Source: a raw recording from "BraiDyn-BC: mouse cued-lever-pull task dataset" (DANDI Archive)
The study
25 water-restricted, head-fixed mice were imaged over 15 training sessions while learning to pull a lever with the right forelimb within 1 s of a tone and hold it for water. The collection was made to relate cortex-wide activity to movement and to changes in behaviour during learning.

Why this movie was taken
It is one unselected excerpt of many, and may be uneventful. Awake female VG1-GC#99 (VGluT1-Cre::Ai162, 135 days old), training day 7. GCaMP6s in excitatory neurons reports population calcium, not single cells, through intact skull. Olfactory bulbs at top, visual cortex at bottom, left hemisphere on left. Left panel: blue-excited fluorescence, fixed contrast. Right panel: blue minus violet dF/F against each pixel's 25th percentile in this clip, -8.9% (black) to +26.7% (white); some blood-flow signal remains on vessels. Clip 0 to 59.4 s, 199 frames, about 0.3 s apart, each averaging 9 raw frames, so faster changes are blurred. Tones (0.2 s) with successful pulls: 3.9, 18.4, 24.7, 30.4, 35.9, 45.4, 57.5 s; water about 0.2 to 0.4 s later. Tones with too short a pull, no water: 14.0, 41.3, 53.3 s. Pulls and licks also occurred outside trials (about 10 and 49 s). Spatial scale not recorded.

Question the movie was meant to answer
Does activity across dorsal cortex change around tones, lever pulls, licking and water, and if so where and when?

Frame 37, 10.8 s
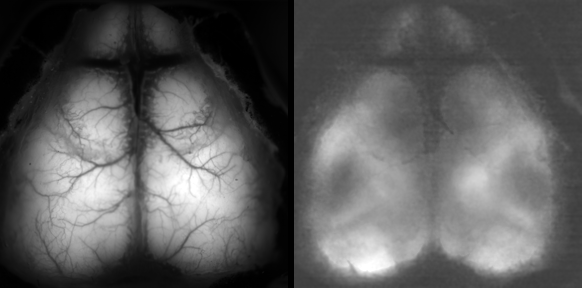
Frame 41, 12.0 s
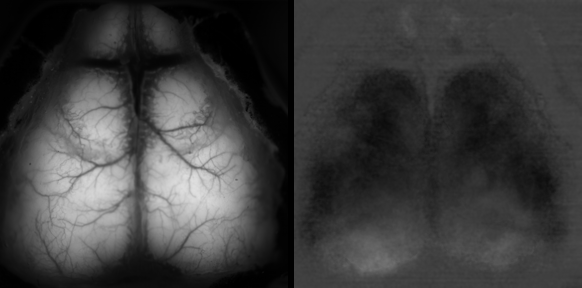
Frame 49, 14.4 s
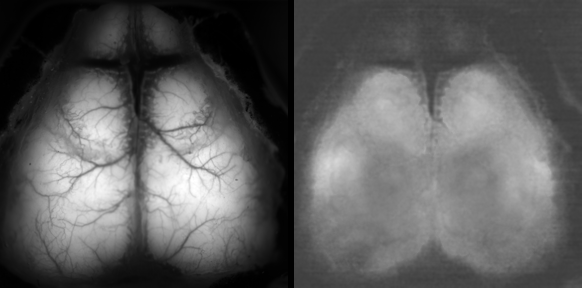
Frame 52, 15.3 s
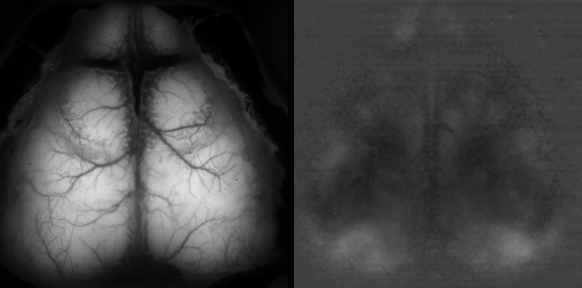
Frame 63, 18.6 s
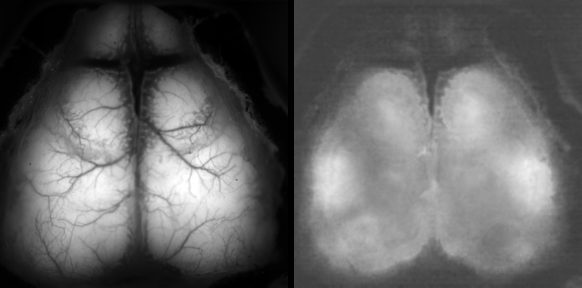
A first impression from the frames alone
Whisker cortex becomes a sharply bounded low island while its neighbours are strongly active, and is the active part in the opposite state. Seen: at 4.8, 6.6, 20.1, 32.1, 37.2, 42.3 and 59.4 s, paired lateral islands stay near or below baseline inside a bright band. At 16.8 s the same islands are among the brightest areas, together with medial frontal cortex, while the paired probable hindlimb or trunk patches are low. The reversal recurs across rewarded, unrewarded and uncued movements. Known: whisker-pad stimulation under anaesthesia activates matching lateral and medial frontal patches in this mouse (from the notes). Inference: the mouse may alternate between still whisking and pulling or licking with little whisking. Active suppression of whisker input or lateral inhibition from neighbouring areas is the less ordinary possibility, because the islands fall while adjacent cortex climbs.

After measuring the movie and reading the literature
Lateral whisker-like patches lag during body-movement activity
In three of four awake mice, paired patches on the sides of the cortex, probably part of the whisker area, often stay dimmer than surrounding cortex that lights up during body movement and brighten with a frontal area at other moments, which fits two overlapping networks, although whisking and inhibition were not measured.

Whisking and inhibition, the two tests the interpretation most needs, cannot be run on these movies. What follows is a spatial and temporal pattern; its cause is inferred.

The paired dark islands are real. At 7 of 7 named frames a bounded patch in lateral cortex on each side is weaker than the cortex around it; at 20.1 s it is about 6% dF/F while the hindlimb/trunk patch is 21%. From 15.9 to 18.6 s the same patches are among the brightest areas, with medial frontal cortex. Blue fluorescence alone shows the contrast. Frame averaging cannot make such a reversal; the percentile baseline affects only the zero level.

Two parts of the description need changing. The island cores are 3 to 10% above baseline, not at or below it. And the islands rise at 12 of 12 event onsets, parting from the surround afterwards: in 7 of 7 rewarded trials, 2 of 3 unrewarded tones and 1 of 2 uncued pulls.

Besides general activation, the island follows medial frontal cortex. Surround alone explains 54% of its variance, both together 85%; weights are positive in 5 of 5 awake movies. Two overlapping networks would give this. A suppressing surround predicts a negative weight, though a shared drive could hide one.

Both states are clear in 4 of 5 awake movies, 3 of 4 mice. The fourth mouse goes against the account: little dark island, no frontal partner in the seed map, and frontal activity that follows body movement (r 0.80). In the same mouse at rest, the deepest island comes with body movement and no recorded lick or pull, and the brightest with the body still; yet during later movement with licking the islands nearly vanish and contrast rises at 4 of 4 lick onsets. So neither licking nor movement alone fixes the state.

Calling the patch whisker cortex is plausible but incomplete. The anaesthetised whisker-pad response peaks about 30 pixels behind the island and covers its core at about half strength; the posterior band that is bright when the island is dark also lies in it. That brightness means whisking is also uncertain: published barrel recordings find more units falling than rising during whisking.

The source paper describes quick recovery of secondary motor cortex and sustained limb and nose cortex after the pull; its Fig. 7c may show the islands. The nearest known result I opened is the bilateral barrel-motor network mapped from single neurons (PMC5328594). What remains new is a movement-state example of it. Scoring whisking in the dataset's face videos is the deciding test.

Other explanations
1. Licking or pulling replaces or suppresses whisking. For: contrast falls in 7 of 7 rewarded trials, 10 of 10 lick onsets in the main movie and 11 of 13 in #78. Against: the deepest low at rest has no recorded lick or pull; contrast rose at 4 of 4 lick onsets in that movie; only 3 of 6 fell in #85 and 2 of 4 in #124. Neither necessary nor sufficient across movies, but may dominate in rewarded trials. 25%.
2. Lateral inhibition or active suppression of whisker input. For: sharp edges; the island falls while hindlimb rises at 18.6-20.1 s; island below its pre-event level at 1.2-2 s in 2 of 7 rewarded and 4 of 5 other events (in the latter the surround had mostly fallen too, except at 41.3 s). Against: surround weight positive in 5 of 5 movies, though a shared positive drive could hide inhibition; the fall from 18.1 to about 5 in 1.5 s is a time constant near 1.2 s, compatible with lost drive plus slow GCaMP6s decay (inference). Not testable here. 10%.
3. Blood-flow artefact. Against: same contrast in blue alone (r 0.96, 0.96, 0.98, 0.97, 0.86), violet not opposite at 20.1 s. For: violet differed between island and surround by up to about 6% at the resting low (0.4 against -5.6%), so correction enlarges the contrast there (blue alone 5.6 against 18.0%; corrected 5.2 against 23.7%). It changes the size, not the existence. 2%.
4. Whisking lowers, not raises, the island. For: in PMC10860602 40 of 82 regular-spiking barrel units fell and 17 rose during whisking. Against: only co-activation with medial frontal cortex. 20%.
5. One global arousal signal. Against: spatial reversal; surround alone explains 45-81%. In #124 (81%) it nearly suffices. 5%.

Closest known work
Nearest: PMC5328594 (opened, passages). Spike-triggered widefield maps of a single barrel-cortex neuron show barrel plus motor cortex of both hemispheres, with hindlimb as the reference region, and consensus cortical networks are attributed to axonal projections. Same: the bilateral barrel-motor network. Left as new: only that in this task and at rest the lateral patch is dimmer than movement-active cortex and reverses with medial frontal cortex.
PMC7332290 (opened, passages): cued licking, widefield GCaMP, maps relating tongue, whisker and hindlimb movement to cortex after global-signal regression; separate hindlimb, barrel and ALM traces. Same: body-part networks around licking. Differs: reversal not described in passages read; it also reports tongue, hindlimb and whisker movements together around licking bouts, which speaks against a simple lick-without-whisking account.
PMC5196025 (opened, passages): whisker motor cortex initiates whisking and receives strong drive from whisker sensory cortex; but its L2/3 neurons mostly reduce firing during whisking, which speaks against medial frontal brightness meaning whisking. No widefield island.
PMC10860602 (opened, passages): more barrel units fell than rose during whisking.
PMC8285666 (opened, passages): widefield; transient deactivation of orofacial cortex after whisker stimulation, the opposite assignment.
PMC9671502 (opened, passages): widefield before self-initiated lever pulls, barrel and limb cortex separate; no such reversal in passages read.
PMC6768091: not available.

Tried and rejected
Opposite violet pattern: not seen at 20.1 s. Lick-locked suppression as the sole cause: 0 of 4 lick onsets in the resting movie of the same mouse showed a fall. Below-baseline island: rejected. Exact match of island and anaesthetised whisker-pad response: overlap is only partial after registration (correlation 0.95); the unregistered overlay in a check was not used for location. Olfactory bulb runs against the contrast (r -0.68), not pursued. Not run: circular-shift test in other movies; atlas alignment; whisking score; inhibitory imaging. One literature search on cortical motifs was refused because the allowance was used up, so the search is incomplete.

